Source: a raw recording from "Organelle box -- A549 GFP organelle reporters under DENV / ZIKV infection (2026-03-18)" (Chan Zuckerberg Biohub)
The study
Live A549 human lung adenocarcinoma cells, each well carrying one GFP-tagged organelle marker (six markers in all), were imaged in 3D every 6 h on a spinning-disk confocal. There were four conditions: two uninfected replicate wells, one with dengue virus and one with Zika virus. The collection allows organelles and cell shape to be compared across conditions.

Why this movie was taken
It is one of 9 dengue fields (well C5) for this marker; Zika (D5) and uninfected (A5, B5) fields share its layout and fixed contrast. It was not chosen for what it shows. Left: GFP-tagged ATP1B3, a plasma membrane marker, as a maximum projection that may not span the whole cell depth; gamma 0.7, and the brightest parts can saturate. Right: label-free phase, one plane, reconstructed from brightfield. Scale 0.353 µm per pixel. Four frames, at 0, 6, 12 and 18 h after the first; filming began a few hours after virus was added, dose not given. No channel reports which cells are infected. Cells can move, divide or detach unseen between frames. Bleaching, drift and focus are uncorrected; fields of one well may overlap and are not independent replicates.

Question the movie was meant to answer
Do the ATP1B3 signal and the shape, number or arrangement of cells change over 18 h in a dengue-virus well, and if so, how?

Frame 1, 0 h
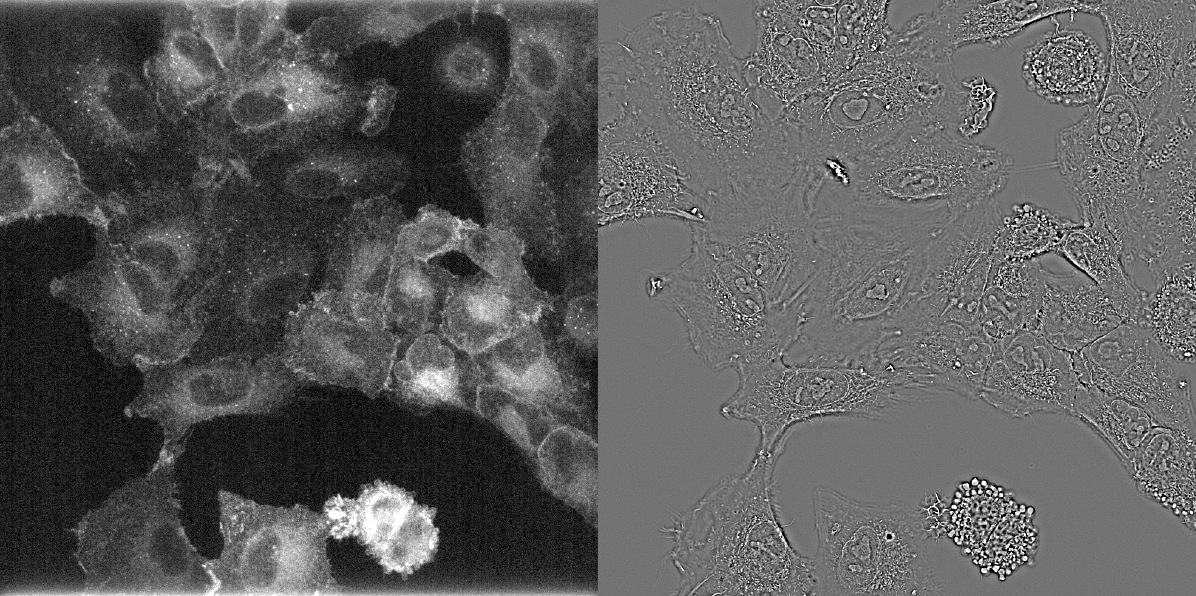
These A549 lung epithelial cells carry GFP on ATP1B3, a β subunit of the Na⁺/K⁺-ATPase. From other work, the β subunit joins a catalytic α subunit in the ER, helps it fold, and travels with it through the Golgi to the plasma membrane, where the pump maintains the sodium and potassium gradients that set cell volume and membrane potential (PMC8192048). Dengue virus enters by endocytosis and replicates on remodelled ER, so infection could disturb pump delivery, adhesion or survival. This early, few effects would be expected, and nothing here identifies infected cells.

The cells now form an incomplete sheet with open gaps. Broad, thinly spread cells lie beside a tighter cluster, where ATP1B3 traces cell contacts and ruffled free edges. Many cells also hold a hazy pool beside a dark nucleus, probably pump subunits in the ER and Golgi, although the projection adds membrane above and below. Marker level differs between neighbours, probably through uneven expression and cell thickness. A separate granular cell sits rounded inside the upper gap.

Below the sheet stands a rounded body covered in blebs. A bright internal seam with a nuclear shadow on either side makes it a closely apposed pair or a binucleate cell rather than one ordinary cell. Folded membrane stacked in projection could explain its intense signal. It may have just divided or be injured; one frame cannot decide, or implicate virus.

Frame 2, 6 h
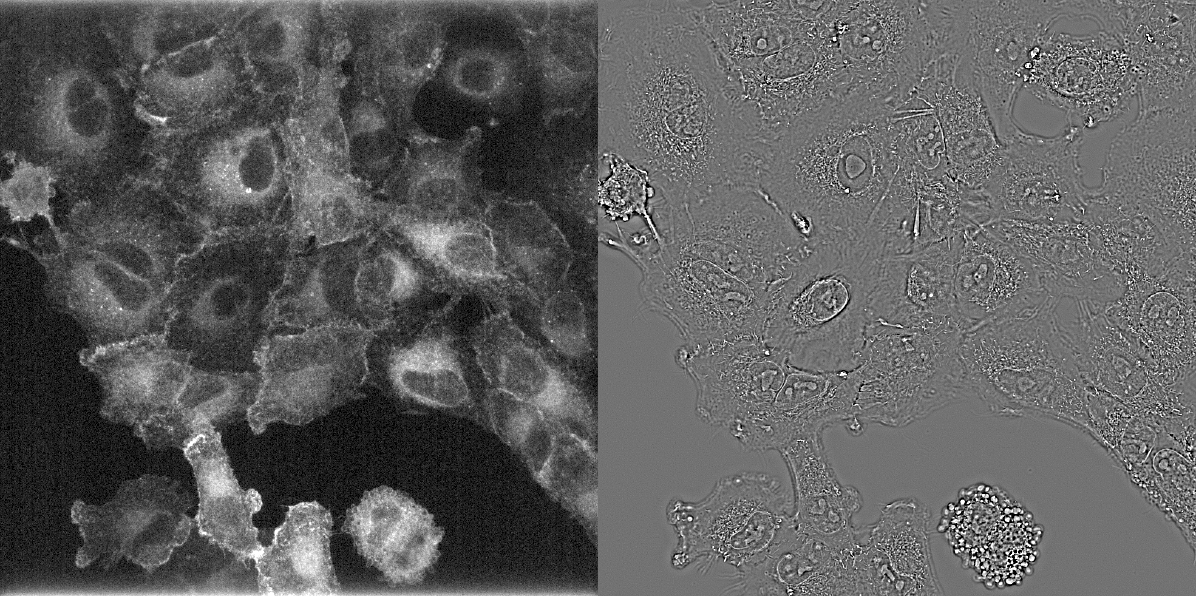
The sheet is rearranging and mostly spreading: A549 cells have moved into much of the upper gap, the left and lower gaps have also narrowed, and the tight cluster has loosened into broader cells whose ATP1B3-lined edges still meet. Open area falls from about 22% to 16% of the field. Uninfected fields close their gaps over the same interval too, so crawling, spreading and renewed adhesion explain this without virus; six hours between frames hides individual paths and any divisions. The granular, rounded cell near the upper gap now looks flatter, so it probably reattached.

Several cells show a clearer ATP1B3 crescent beside the nucleus, while their borders remain marked. Pump subunits are thus still present at or near the surface; the crescent could be ER and Golgi cargo, but flattening or a focus shift could also sharpen it. Uninfected cells carry such broad crescents as well.

Below the sheet, what is probably the same blebbed body stays unspread. It still has a nuclear shadow on each side, but its signal is much lower and its seam softer, so some folded membrane has probably flattened. A pair that divided and has not spread, or a binucleate cell, fits as well as injury; death is not shown. At the left margin, a small cell on thin tethers has probably retracted. Neither can be tied to dengue: a similarly blebbed, marker-bright cell sits at the edge of an uninfected field at 0 and 6 h.

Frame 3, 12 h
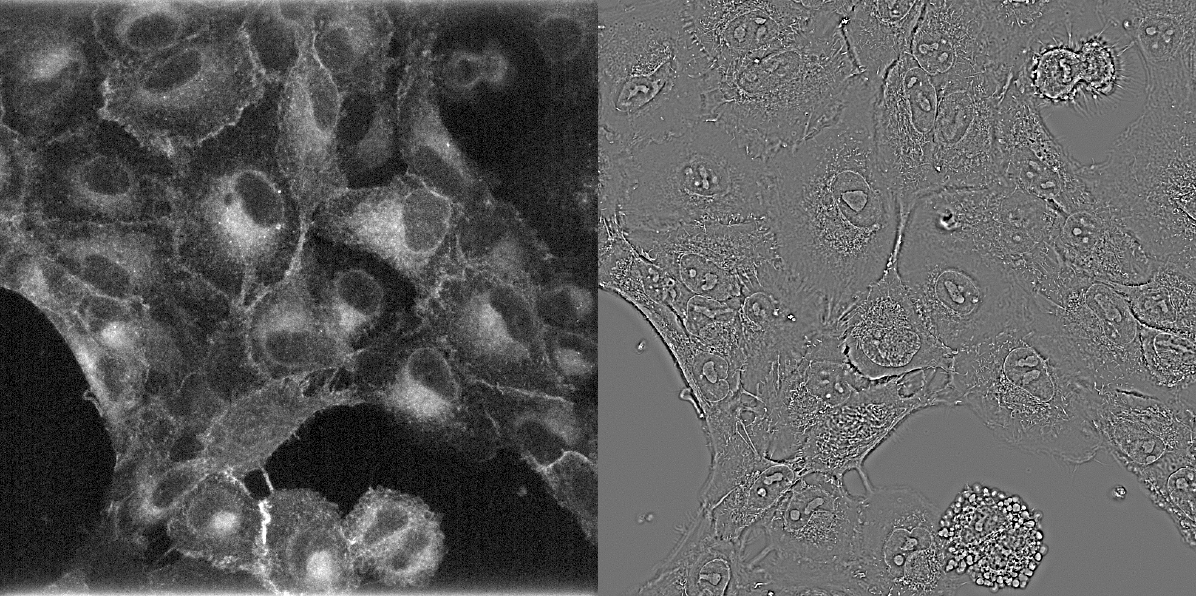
ATP1B3 is gathering beside the nucleus: several cells now hold a compact, smooth, strongly marked pool where most had a broad haze. Counted by one rule, such spots rise from about three at 0 and 6 h to nine, while four uninfected fields show three or four each at this time; another field of the dengue well shows fourteen. Infection is therefore a reasonable suspect. In other work, flaviviruses including dengue concentrate ER into perinuclear replication compartments (PMC10754076), which could collect pump subunits still in the ER; a tightened Golgi would look similar. Borders stay labelled and typical cell signal has hardly changed, so pump delivery has not obviously failed.

The sheet meanwhile keeps rebuilding by crawling and pulling, as uninfected sheets do. Cells below it have joined its lower edge, which bows smoothly around the gaps, suggesting edge tension. In the centre, neighbours stay linked by stretched ATP1B3-lined strands, probably retraction fibres or lasting adhesions. An intense seam between two lower cells may be steep, stacked contact membrane rather than recruited pump.

The spread granular cell by the upper gap has become a dumbbell of two rounded lobes with radiating retraction fibres, and ATP1B3 outlines both lobes and the waist. Late division is the likelier reading, though retraction could look similar. The blebbed body persists with two clear nuclear shadows across an ATP1B3-marked seam, so it is a pair or a binucleate cell and has not disintegrated. The retracted cell at the left margin is no longer identifiable.

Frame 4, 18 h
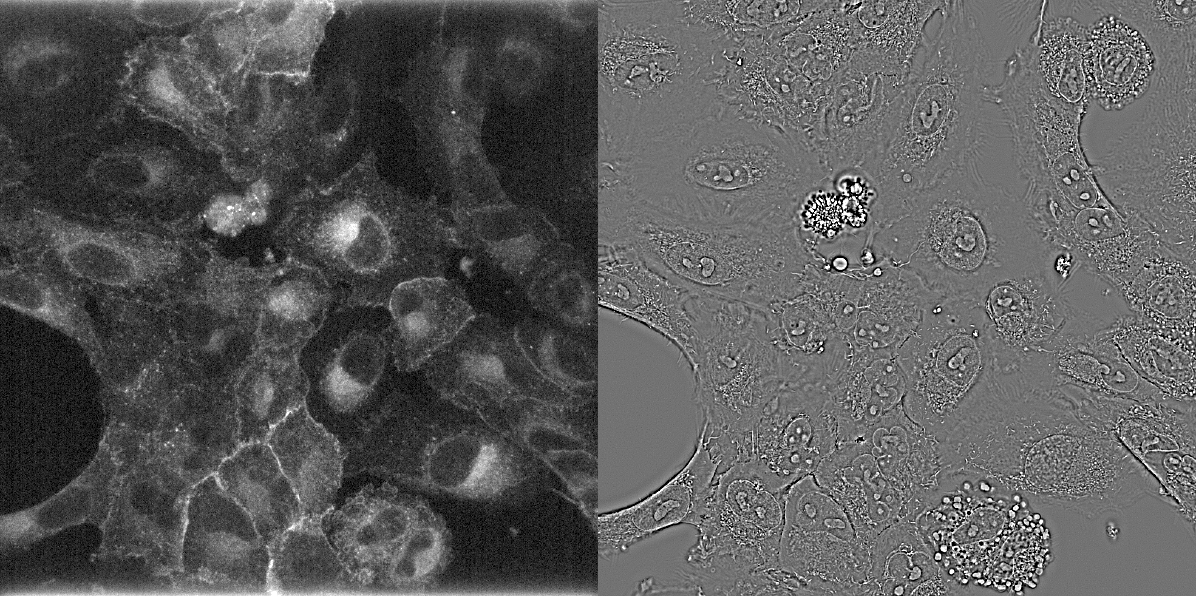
The ATP1B3 pattern has shifted further toward the nucleus: about a dozen compact juxtanuclear spots stand out while many broad cells have dimmed between nucleus and edge. Typical cell signal falls by about 30% from 12 h, to roughly 28% below the start. Another field of the dengue well ends with a similar number of spots and a fall of about 45%; four uninfected fields end with three to six spots and falls of up to 18%. The difference fits infection, but not proof of it. From other work, dengue represses host translation, including in A549 cells (PMC5225315), and β subunits held in the ER mean less pump at the surface (PMC7073107); thinner lamellae or focus could also dim cells, and one uninfected well lost about 20% over this last interval.

A549 cells have filled over half of what remained of the lower gap, and an elongated cell now bridges the bottom of the left gap, whose edge still bows as if under tension. The stretched central strands have gone, and several lower cells meet along continuous ATP1B3-lined borders, so adhesion and surface marker persist there.

One cell in the upper centre has probably died: a compact, marker-bright, fragmented body with vesicles nearby lies where a spread cell with one large nucleolus and a strong pool stood at 12 h, and that cell can no longer be recognised. Where the dumbbell was, two granular cells now sit side by side, one rounded and one elongated, each with a clear nucleus, which favours completed division over death. The lower blebbed body is flatter and broader, with two intact nuclei, so it is a living pair or binucleate cell. The single death cannot be attributed to dengue.

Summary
ATP1B3 is a β subunit of the Na⁺/K⁺-ATPase. From other work, it pairs with an α subunit in the ER and travels through the Golgi to the plasma membrane, where the pump sets ion gradients and cell volume (PMC8192048). Here it marks A549 borders and ruffles, plus internal pools that are probably secretory cargo.

At 0 h the cells form an incomplete sheet with a tight cluster. By 6 h that cluster has loosened and cells have spread into much of the upper gap. By 12 h cells have joined the lower edge, which bows as if under tension, while stretched strands link central neighbours. By 18 h most of the original lower gap is filled, and several cells there share continuous, marked borders; open area has fallen from about 22% to 8% of the field. Compact juxtanuclear ATP1B3 pools become common at 12 and 18 h, and by 18 h many cells are dimmer elsewhere. A blebbed pair or binucleate cell persists throughout and finally flattens, one cell has probably divided, and a fragmented, probably dead cell appears at 18 h. The sheet remodels without general collapse.

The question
Largely answered for what changes, partly for why. Cell shape and arrangement change clearly, but four uninfected fields close their gaps as well, so this needs no virus. The ATP1B3 pattern does differ. Compact juxtanuclear spots rise from about three to twelve here and from one to about twelve in another field of the same dengue well, while uninfected fields end with three to six. Typical cell signal falls about 28% here and 45% in the other dengue field, against 5 to 18% in the uninfected ones. The pool difference is the firmer; the dimming depends more on thickness, focus and masking, and one uninfected well also dimmed late. Borders remain labelled, so pump delivery has not stopped. More cells occupy the lower region, but movement and division cannot be separated. The association with dengue rests on one infected well, infected cells are unmarked, and the fields may overlap, so cause is not proven. The single death and the blebbed body cannot be tied to virus; a similar blebbed, bright cell also appears in an uninfected field.

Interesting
1. Compact juxtanuclear pools appear in both dengue fields and stay scarce in uninfected ones. Flaviviruses including dengue gather ER into perinuclear replication compartments (PMC10754076), so trapped ATP1B3 in remodelled ER is a good guess; a compacted Golgi or slowed export are alternatives. Confidence is high in the pattern, moderate in the link to infection, low in the compartment. Co-staining for viral NS protein or double-stranded RNA, ER and Golgi, with a cargo-release assay, would separate these.

2. Cells dim away from the nucleus by 18 h. Dengue represses host translation in A549 cells (PMC5225315), and in alveolar cells β subunits retained in the ER mean less surface pump (PMC7073107); either could lower surface ATP1B3, but so could flatter cells. Confidence is moderate that it exceeds controls, low in cause. Surface labelling, full z-stacks and single-cell infection markers would test it.

3. The blebbed body keeps two nuclear shadows and an internal seam from 0 h and ends with two intact nuclei while flattening. Daughters slow to spread, or a binucleate cell after failed cytokinesis, fit better than death. Persistence is fairly certain; identity is not. Faster 3D imaging with DNA, membrane-integrity and caspase reporters could decide.

